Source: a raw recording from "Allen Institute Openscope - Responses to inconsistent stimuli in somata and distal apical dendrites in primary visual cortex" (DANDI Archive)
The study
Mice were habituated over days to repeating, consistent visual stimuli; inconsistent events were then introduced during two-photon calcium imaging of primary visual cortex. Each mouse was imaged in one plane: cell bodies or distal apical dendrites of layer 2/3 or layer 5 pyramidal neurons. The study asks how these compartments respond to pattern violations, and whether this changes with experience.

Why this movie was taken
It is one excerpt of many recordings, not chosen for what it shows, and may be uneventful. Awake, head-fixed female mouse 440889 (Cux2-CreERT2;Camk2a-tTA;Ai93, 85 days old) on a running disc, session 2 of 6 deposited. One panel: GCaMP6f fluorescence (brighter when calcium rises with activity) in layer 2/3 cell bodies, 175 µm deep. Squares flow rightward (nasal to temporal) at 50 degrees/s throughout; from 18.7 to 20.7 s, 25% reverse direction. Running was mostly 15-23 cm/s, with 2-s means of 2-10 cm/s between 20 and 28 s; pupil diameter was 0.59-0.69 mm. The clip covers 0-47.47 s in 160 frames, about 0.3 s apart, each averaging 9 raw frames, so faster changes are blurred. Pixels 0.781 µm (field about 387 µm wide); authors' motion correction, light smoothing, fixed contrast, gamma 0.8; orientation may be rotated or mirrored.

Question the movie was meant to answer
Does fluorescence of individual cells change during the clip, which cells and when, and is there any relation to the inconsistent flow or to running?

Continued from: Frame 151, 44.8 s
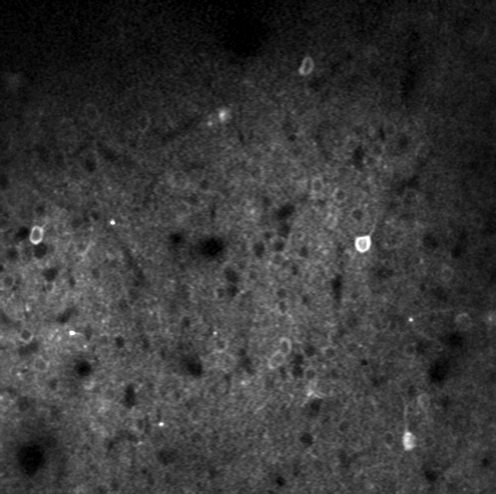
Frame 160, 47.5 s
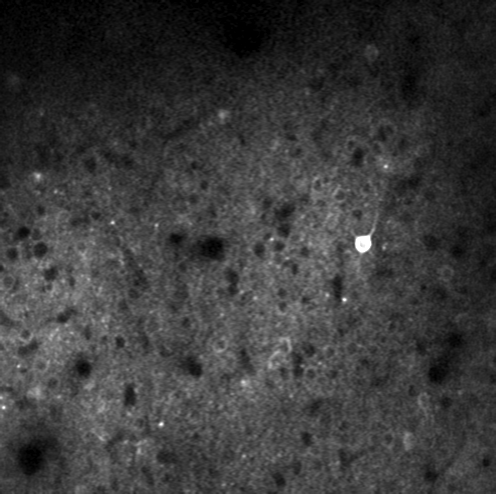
Layer 2/3 activity narrows to mainly one strongly active neuron by the end of the clip, about 27 s after the violation ended. The right-of-centre neuron peaks again at 45.1 s, dims by 45.7 s, recovers at 46.0 s, falls to a faint ring by 46.9 s, then saturates again with a long dendrite by 47.2-47.5 s. Calcium clearance alone cannot produce these rebounds, so separate spike bursts probably did.

The short-process cell flashes at 45.4 s and falls by more than half by 45.7 s, in keeping with its earlier decays. The left-edge neuron is gone by 45.4 s. The lower-right neuron dips and rebrightens at 45.7 s before fading, and the lower-left and upper cells light together at 46.9 s.

Across the clip, individual cells clearly change at both running speeds. The reversal also stands out: about nine distinct sources per frame were lit during it, against a usual three, and no 2-s stretch away from it matched that. The step at 18.8 s preceded the slowing, so a violation or motion-direction response is plausible. A single event cannot prove it, since two sources were already rising and smaller clusters came without any reversal.

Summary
Layer 2/3 pyramidal neurons integrate visual, recurrent, feedback and running-related input. When they spike, calcium enters and GCaMP6f brightens, then dims over several hundred milliseconds as calcium clears and the indicator unbinds. Here, most somata stayed near baseline while a changing few burst, typically about three distinct sources per frame; dim cells may still have fired single spikes, which are often missed in this mouse line [PMC8060029]. One very bright cell at 0.0 s soon faded and later rebursts argue against chronic calcium loading. The short-process cell burst irregularly through the clip, near 5, 11, 15, 20.0, 21.8, 31, 37.6, 42.7 and 45.4 s. Around the reversal (18.7-20.7 s) activity rose abruptly: about nine sources lit at 18.8 s, eleven at 19.1 s, and about nine per frame on average until 20.7 s. A smaller group followed at 22.4-23.3 s, while running was slow and the pupil was widening. Lesser groups appeared near 31-32, 36-39 and 41-43 s, separated by quieter periods. The right-of-centre neuron burst repeatedly and was the main strongly active cell at 47.5 s. Saturated somata often became rings again as they dimmed, so their nuclei still largely excluded the indicator. The pattern is sparse, cell-specific drive with some shared input, plus a transient recruitment at the reversal.

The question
Largely yes for cells changing, and suggestively yes for the violation. Individual cells clearly change: a neuron with an upward process and a lower-right cell at 20.3 s, a lower-left cell at 29.9 s, an upper-right cell and the short-process cell at 37.6 s, and the right-of-centre neuron at 47.5 s. The number of active sources tripled within one frame of the reversal and stayed high until it ended; no other 2-s stretch away from it matched that. Some 23 somata and dendrites were nearly twice as bright then as at any other time, where the same test typically finds four and at most ten. V1 is known to respond to perturbed visual flow, more strongly during running [PMC8655498], and mean running had not slowed at 18.8 s. Caution is needed: two sources rose before the reversal, this is one event, and slowing and pupil dilation from about 20 s confound the later part. Three comparison clips, all recorded while the mouse was still or nearly so at the reversal, showed a small rise (same animal, another session) or none (another animal). The other animal also had a surge with no violation. No simple relation to running speed is clear: bursts occurred during fast and slow running, including a second slowing at 30-32 s.

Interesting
1. The neuron with the upward process was dark until 20.0 s, saturated at 20.3-20.6 s, gave one weaker signal at 21.8 s and did not burst comparably again. It may prefer the reversed direction, signal the violation, or respond to slowing and arousal, which the pupil tracks [PMC5105162]. Confidence is low from one event. Repeated reversals, direction-tuning tests and matched running would separate these.

2. The left-of-centre cell and the upper cell of the adjoining lower-left pair burst together near 5, 9, 15, 21.5, 22.4-23.9 and 31 s (correlation 0.53, against at most 0.24 when one trace is shifted in time). They probably share visual or recurrent input. Confidence in the coactivity is moderate to high, in its cause low. Receptive-field mapping and photostimulation of either cell would test it.

3. The right-of-centre neuron's dendrites dimmed before its soma at 23.3-23.9 s and about 41-42 s. Thin dendrites may clear calcium faster, or action potentials may invade them incompletely. The sequence is fairly sure, the cause less so, because the soma saturated the display. Faster volumetric imaging with unsaturated traces, paired with somatic recording, would test it.

